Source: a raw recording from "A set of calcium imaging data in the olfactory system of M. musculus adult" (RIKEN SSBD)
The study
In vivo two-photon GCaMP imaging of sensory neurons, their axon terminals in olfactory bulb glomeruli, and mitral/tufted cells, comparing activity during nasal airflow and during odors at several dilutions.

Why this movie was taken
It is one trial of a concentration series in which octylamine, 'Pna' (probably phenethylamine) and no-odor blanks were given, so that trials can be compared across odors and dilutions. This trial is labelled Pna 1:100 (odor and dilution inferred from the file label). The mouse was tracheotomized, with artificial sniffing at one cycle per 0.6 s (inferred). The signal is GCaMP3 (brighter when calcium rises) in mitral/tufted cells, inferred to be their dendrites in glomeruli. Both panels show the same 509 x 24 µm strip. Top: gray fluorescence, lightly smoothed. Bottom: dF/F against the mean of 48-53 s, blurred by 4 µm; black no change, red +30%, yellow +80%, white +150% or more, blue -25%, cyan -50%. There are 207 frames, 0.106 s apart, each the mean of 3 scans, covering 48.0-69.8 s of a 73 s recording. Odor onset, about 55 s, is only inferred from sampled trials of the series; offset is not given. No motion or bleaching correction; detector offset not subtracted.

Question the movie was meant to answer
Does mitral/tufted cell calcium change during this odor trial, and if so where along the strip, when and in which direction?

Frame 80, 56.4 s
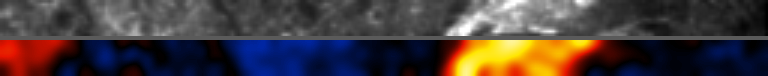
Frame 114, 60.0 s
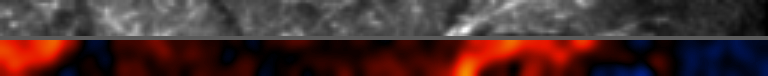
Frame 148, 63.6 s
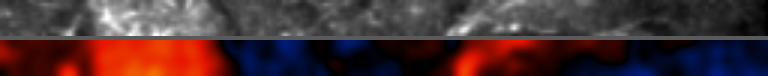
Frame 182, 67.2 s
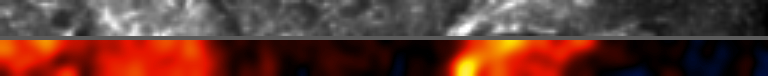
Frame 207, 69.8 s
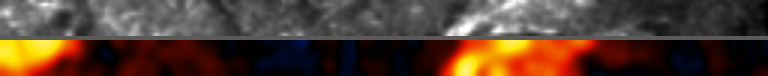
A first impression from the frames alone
Two neighbouring tufts alternate like a seesaw through three epochs. Seen: the near-end tuft is raised from about 56.4 to 61.8 s while its neighbour is dipped or near baseline. The neighbour is strongly raised from 61.7 to about 66 s while the near-end tuft is low and then partly recovers. From 67.3 s the near-end tuft climbs to its maximum while the neighbour fades to weak pulses. The exchange is imperfect: both are high at 61.7 s and both are moderately raised at 65-67 s. Inference: reciprocal inhibition between the glomeruli, through short-axon or periglomerular cells or deeper granule cells, could let one rise as the other weakens. Independent receptor-driven time courses could also coincide. The notes tested inhibition from the strong first tuft and found it a poor fit, but did not test the near-end tuft, which is the closer candidate.

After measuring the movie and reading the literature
Neighbouring glomeruli share an odour-off timetable, not a seesaw
Two neighbouring clusters of output-neuron dendrites in a mouse's olfactory bulb seem to take turns in one strong-odour trial, but they rise together for much of it, do not alternate in any of four other trials, and give no good evidence that one switches the other off.

What cannot be tested comes first: odour offset is not recorded, sensory input was not imaged, and there is one trial at this dose. Cause is therefore inferred.

The first reader saw two neighbouring dendritic tufts exchange activity through three epochs and proposed reciprocal inhibition. The levels are real. In the Pna 1:100 trial the near-end tuft (A) averages +64% while its neighbour (B) is at baseline; B then jumps, A collapses and recovers, and A ends at +127% against +29%. Shifts are at most 0.3 pixel and texture is preserved.

The seesaw appears in 0 of 4 other movies and is incomplete in this one. A and B rise together during odour (r = +0.90) and at 63-66.5 s (+0.75). They diverge only after 66.5 s (-0.82, five sniffs). Over the whole response r is +0.08, and they moved oppositely in 9 of 22 sniff-to-sniff steps. At the handover B rises while A is still high; A falls afterwards, so B is not released by A.

The other trials suggest why the exchange looks sharp. In 3 of 3 Pna trials, and not in the blank, B and the far end step up and A steps down at about 61-62 s, beyond any step in the null. The simplest inference is odour offset. Pairing A from this trial with B from the four others, where interaction is impossible, gives post-offset correlations of -0.39 to -0.85; the real pair is -0.61. With octylamine, B fades late while A stays at baseline, meeting the reader's own refutation test. The late climb in A is shared with the strong tuft D (r = 0.93), and occurs in the one trial at 1:100. Recovery from block, saturation or inhibition as odour washes out would fit, untested.

Several measurements go the other way. After removing the middle tuft, the whole-window correlation is -0.59, just beyond its four cross-trial values (-0.55 to +0.05); sniff-to-sniff changes give -0.51 after removing C and E; and B changes precede opposite A changes by two sniffs (-0.64). These could reflect B's offset burst lowering A, or simply slower decay in A. The partial reverses in the other Pna trials (+0.76, +0.86). D steps up here near 61 s but down at weaker doses. A broad onset dip in B and C (about -17%) is compatible with general lateral inhibition.

Offset responses and dose-dependent suppression are already described; the likely source paper could not be read. These are ordinary response dynamics in one strip of one mouse. Pair-specific inhibition is not supported, though weak antagonism is not excluded.

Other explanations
1. Inhibition between A and B (the proposal). For: divergence after 66.5 s (5 sniffs), partial -0.59, partial on changes -0.51, B leading opposite A changes by two sniffs: -0.64 here, and weaker at -0.41 and -0.25 in the other Pna trials. A one-way effect of B's offset burst on A is thus not excluded. Against: A and B rise together in two epochs; raw and partial correlations are positive in Pna 1:2700 and 1:8100, with A about as large or larger; in octylamine B rises to about +1 while A is at +3; B rises before A falls; the two-sniff lag is also what a shared offset gives if A simply decays more slowly. About 10% as a substantial cause.

2. Broad inhibition by the active population. For: B and C both dip about 17% as D turns on. Against as a full account: B and C return towards baseline while A stays high, and C does not mirror A late. About 40% as a component at onset; not pair-specific.

3. Motion, focus or bleaching: shift at most 0.3 px, pattern preserved, blank without the steps. About 2%.

4. Airflow or valve change at odour end, rather than a true OFF response. For: far end joins in. It is missing in the blank, but whether a valve switched in the blank is unknown. Cannot be separated; about 20% for the brief transient only.

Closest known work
Nearest: PMC3578271 (passages opened): juxtaglomerular neurons with calcium rises at odour offset, whose latency follows odour duration. Same: rise tied to (here probable) odour end. Differs: interneurons and 2 s pulses; here mitral/tufted tufts, offset inferred.

PMC11908152 (passages opened): mitral/tufted glomeruli with non-monotonic dose responses and suppression that grows with excitation, explained by a model with interglomerular inhibition. Same: a stronger dose gives a weaker D response. Differs: no alternating pair or late rebound in the passages read.

PMC3610170 (passages opened): apparent offset responses in mitral/tufted glomeruli when awake mice sniff in bursts. Differs: sniffing here is artificial.

PMC5890244 (passages opened): sister mitral/tufted cells with diverse, concentration-dependent responses; general support only.

PMC4801895 (not opened, abstract start seen): optogenetic mapping of inhibition between glomeruli.

Left as new: only the shared late climb of A and D at the strongest dose, in one trial; not found in the passages read.

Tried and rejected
- Epoch and whole-window correlations: sign is not consistently negative. The post-offset value depends on binning (-0.35 in a check, -0.61; range -0.70 to +0.03), so it is weak evidence either way.
- Partial given C: negative here (-0.59), positive in Pna 1:2700 and 1:8100 (+0.76, +0.86).
- Cross-trial null: real pair lies inside it after offset, at its edge for the whole-window partial. Some pairings used the blank, so slow drift alone can yield large values; four surrogates are few.
- Circular shift: zero-lag 0.08 within -0.54 to +0.51.
- Display and processing: regions, bin phase varied. Correlation does not depend on the unsubtracted detector offset, though dF/F size does. Averaging 3 scans cannot create changes over seconds. Shared neuropil light and smoothing would add positive correlation and could hide weak antagonism. The excerpt ends at 69.8 s of 73 s, cutting the last epoch short.
- A check was a script error, rerun as a check. Trial 19 was not available.

